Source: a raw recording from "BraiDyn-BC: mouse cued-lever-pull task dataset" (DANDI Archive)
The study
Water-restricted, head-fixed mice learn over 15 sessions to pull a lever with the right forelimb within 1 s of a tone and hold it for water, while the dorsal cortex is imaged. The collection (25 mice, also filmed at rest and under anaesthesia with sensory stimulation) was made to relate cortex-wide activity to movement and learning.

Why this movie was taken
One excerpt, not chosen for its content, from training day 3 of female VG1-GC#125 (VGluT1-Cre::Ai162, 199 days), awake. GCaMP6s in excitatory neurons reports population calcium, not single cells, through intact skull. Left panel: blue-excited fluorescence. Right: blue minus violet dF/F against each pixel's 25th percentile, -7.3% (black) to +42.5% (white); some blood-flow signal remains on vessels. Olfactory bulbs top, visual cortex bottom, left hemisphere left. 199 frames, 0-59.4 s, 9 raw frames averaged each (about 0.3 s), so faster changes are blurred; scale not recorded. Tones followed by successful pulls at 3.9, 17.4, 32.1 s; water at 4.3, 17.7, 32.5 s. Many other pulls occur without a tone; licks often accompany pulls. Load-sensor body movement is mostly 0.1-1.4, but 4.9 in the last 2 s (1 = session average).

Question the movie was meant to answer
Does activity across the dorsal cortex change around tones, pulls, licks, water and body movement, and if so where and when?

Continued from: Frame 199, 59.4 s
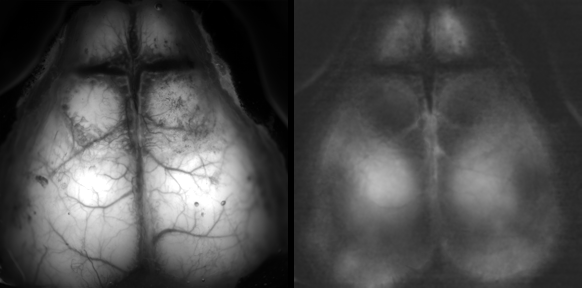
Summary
Excitatory neurons across the dorsal cortex fire in brief, mostly bilateral bursts separated by quiet spells of about a second or more. GCaMP6s reports their pooled calcium. Typically, anterolateral frontal cortex and the lateral margins lead, within about 0.3 s of a registered pull. Activity then shifts over about a second to paired central-parietal patches, probably limb or trunk somatosensory cortex, and sometimes to visual cortex.

This sequence followed rewarded pulls (frontal peaks at 4.8, 18.3 and 32.7 s), but also accompanied uncued pulls (10.2, 22.5, 25.5, 28.2, 42.6, 45.9, 49.8 and 52.5 s). During the rewarded trials the patches stayed raised for as long as the lever was pulled. Two large bursts, at 12.3 and 54.6 s, had no registered pull or lick. Focal lateral and medial frontal pairs, perhaps whisker areas, appeared with momentary lever deflections at 44.4 and 48.3 s. From 57.6 s, around strong body movement, the patches dominated while anterolateral frontal cortex stayed low. Vessel brightness and undershoots mean blood signal probably distorts some amplitudes; measured image shifts are too small for motion to do so.

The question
The movie answers this in good part. Frontal and lateral cortex rise at pulls, with or without reward, sometimes one sample before the lever registers (9.9, 49.5 s). Neither a rewarded tone nor fresh water is required, and tone, pull and water lie within about half a second, so their separate effects cannot be resolved. Frontal activity preceded the third tone (31.2–31.5 s) with no pull or lick. Licking usually accompanies pulling; frontal cortex fell below baseline within a licking bout (51.6 s), so licking alone does not hold it up. Body movement has its clearest link to the parietal patches: 2 s averages follow the load sensor even without the final surge (r about 0.8), while frontal cortex follows it weakly. The same relation holds in three other clips, two from this mouse and one from another mouse at rest (r about 0.7–0.9). Pulling and body movement overlap, so the two are only partly separable. Learning cannot be judged from one excerpt.

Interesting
1. The parietal patches can separate from frontal bursts: they last through held pulls and dominate at 59.4 s with low frontal activity, yet are missing after 54.6 s, when the animal was still. In other work, locomotion raises spiking and blood volume in forelimb–hindlimb somatosensory cortex but not blood volume in frontal cortex (PMC6893036). They probably report limb or postural movement. Confidence is fairly high for the link, moderate for the body part; test with limb video, frame-by-frame load-sensor regression and the anaesthetised sensory maps.

2. Large frontal bursts can occur without measured movement (12.3, 54.6 s), and the same mouse shows many on day 8 with no pull. Whisking, facial movement, arousal or abnormal synchrony of the kind reported in some other GCaMP6 lines (PMC5604087) could explain them. The dissociation is secure, the cause uncertain; test with face video, faster frames and field-potential recording.

3. The olfactory bulbs usually brighten about a second after frontal bursts (43.8, 51.0 s), though not in strict alternation. Sniffing could explain this, as could blood: locomotion and breathing change oxygenation in the bulb and cortex (PMC6893036). The timing is modestly supported, the cause uncertain; test with respiration recording, violet-channel traces and GFP control mice.

4. Visual and lateral areas show changing partners and favoured sides. Visual activity moves from right to left between 53.4 and 54.0 s, while the probable whisker pairing favours left at 44.4 s and right at 48.3 s. Confidence is low to moderate, given few events; test with whisker and eye video, darkness and whisker trimming across many sessions.

